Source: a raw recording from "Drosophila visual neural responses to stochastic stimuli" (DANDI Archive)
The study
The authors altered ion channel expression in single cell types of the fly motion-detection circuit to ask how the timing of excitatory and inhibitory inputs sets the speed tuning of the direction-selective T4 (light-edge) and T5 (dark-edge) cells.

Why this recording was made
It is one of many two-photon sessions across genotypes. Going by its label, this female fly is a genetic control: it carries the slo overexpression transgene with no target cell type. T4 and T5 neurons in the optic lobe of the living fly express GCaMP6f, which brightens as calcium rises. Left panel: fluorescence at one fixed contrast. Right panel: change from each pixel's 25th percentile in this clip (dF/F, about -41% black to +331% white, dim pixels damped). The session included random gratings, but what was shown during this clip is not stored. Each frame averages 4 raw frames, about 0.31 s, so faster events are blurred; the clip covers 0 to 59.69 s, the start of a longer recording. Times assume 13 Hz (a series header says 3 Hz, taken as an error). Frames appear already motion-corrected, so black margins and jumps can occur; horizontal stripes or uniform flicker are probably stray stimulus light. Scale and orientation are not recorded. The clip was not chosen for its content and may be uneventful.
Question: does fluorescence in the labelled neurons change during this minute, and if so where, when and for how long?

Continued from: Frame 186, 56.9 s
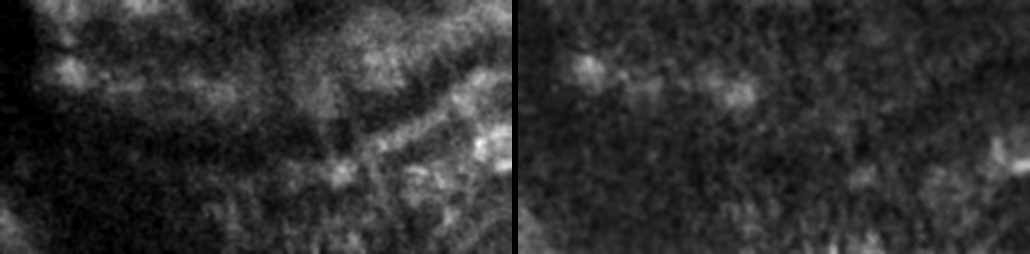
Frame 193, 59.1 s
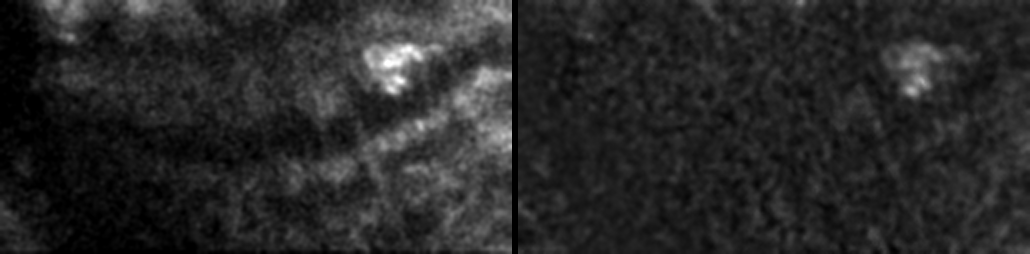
T4/T5 arbors on the neuropil edge across the gap now hold a calcium rise for about two seconds, the clearest response on that side so far. A spot appears there at 57.2 s, a cluster of lobes is bright by 57.5 s, and after a slight dip at 57.8 s it stays strong through 59.1 s. Neurites crossing the gap come and go with tissue movement while the cluster keeps its shape, so displacement or a focus change explains it poorly. Individual sites in the earlier waves usually stayed above half their peak for a frame or two, so drive here is probably sustained or repeated, as from a slow or lingering stimulus.

The 56.9 s patches fade in order: the one furthest toward the dim end is nearly gone by 57.5 s, its neighbour by 58.5 s. They also lit up in that order, and by 57.5 s weaker activity fills much of the edge between the neighbour and the cluster, so a handover toward the bright end that stops at the cluster is now likely. Arbors below the band's bright end peak at about 57.2 s and fade by 58.5 s, so the two sides do not share a time course.

Most other control flies also become active within the last three seconds of the minute, which favours a shared stimulus over spontaneous activity.

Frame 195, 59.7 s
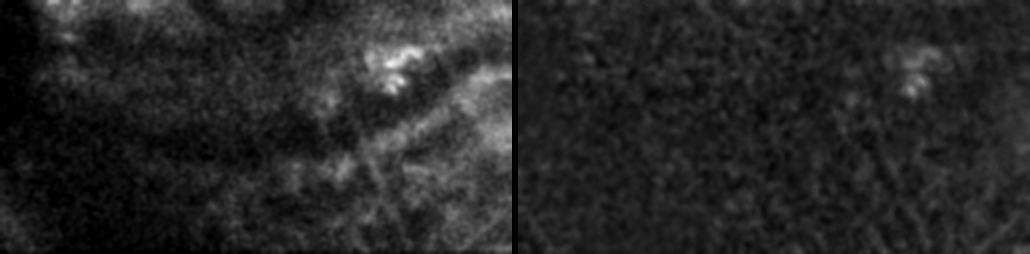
The T4/T5 cluster on the neuropil edge across the gap begins to lose its calcium signal but remains raised when the clip ends, at least 2.2 s after it became bright. Its lobes keep their places while dimming at 59.4 and 59.7 s, when a little over half of the peak rise remains. The diffuse rim and the short process toward the band's bright end weaken most, leaving the compact lobes clearest. In the earlier waves, groups lost most of their signal within about two frames, so slower dimming here suggests that drive is tapering rather than stopping at once, although slower clearance in these arbors could look the same.

No neighbour clearly takes over. A patch toward the dim end lifts slightly at 59.4 s, but it is near noise, and thin streaks in the gap and below the band point to tissue movement.

Over the minute, calcium changed in brief local responses and several travelling sequences, mostly lasting one to two seconds and separated by quiet. The two sweeps below the band and the two along it match activity at about the same times in other control flies, so moving visual stimuli probably drove them, although the stimulus record is missing. The scattered responses at 28.0–29.5 and 52.0–54.5 s have no such match.

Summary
T4 and T5 neurons report local light-edge and dark-edge motion, and their arbors form maps of visual space, so a moving edge should excite neighbouring columns in turn. This population stayed near rest for much of the minute, with short calcium responses in between. Below the dense band, two sweeps passed between arbor groups toward the band's bright end, at 11.4–13.2 and 23.7–25.2 s, at nearly the same pace. In the band itself, two strong waves ran the opposite way at 34.2–36.0 and 46.5–48.0 s, recruiting arbors nearly invisible at rest. Less orderly or local responses appeared at the band's bright end (20.0–21.2 s), on both sides of the band (28.0–29.5 s, while the tissue moved), below it (52.0–54.5 s), and across the gap (56.6–59.7 s). Individual sites in the sweeps stayed above half their peak for about 0.6 s, so drive was probably brief. Other control flies from the same kind of session respond at about the times of the four sweeps, and three of four show the same directions. A shared moving stimulus therefore explains these far better than spontaneous activity.

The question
Yes, fluorescence changes, and the movie shows this clearly for the strong events. The clearest are the two sweeps below the band (from 11.4 and 23.7 s) and the two opposite waves in the band (from 34.2 and 46.5 s), each lasting about 1.5 to 2 s, with individual lobes bright for one or two frames. The 28.0–29.5 s response was widespread but less orderly. The cluster across the gap stayed raised for at least 2.2 s and was still bright at 59.7 s. Weak changes are answered only partly, because tissue movement mimics them, as in the paired streaks at 27.7 s. The movie cannot show which stimulus was presented, separate T4 from T5, or test speed tuning.

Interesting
1. Each sweep was repeated about 12.3 s later, on the same stretch and in the same direction, and other control flies have bursts at these times. Confidence is high that an external stimulus drove them. My guess is a light edge and then a dark edge in each direction, since the two members of each pair recruit only partly overlapping sites. Test: align the full recording to stimulus times and repeat with T4-only and T5-only drivers.

2. Sweeps ran in opposite directions in the band and below it, with no overlap between the strongly responding sites. Neighbouring lobula plate layers receive T4/T5 axons tuned to opposite directions (PMC7069908), so these are probably two such layers. Confidence is high for the directions, moderate for the layer assignment. Test: map direction preference for each territory in the full recording and identify the layers with an anatomical stack.

3. Calcium stayed above half its peak for about 2.5 s in the cluster across the gap, about four times longer than in the sweeps. Drive could be sustained there, or clearance slower. Confidence in the difference is moderate, since it rests on one event. Test: compare decay after identical brief flashes, with faster imaging and simultaneous voltage recording.

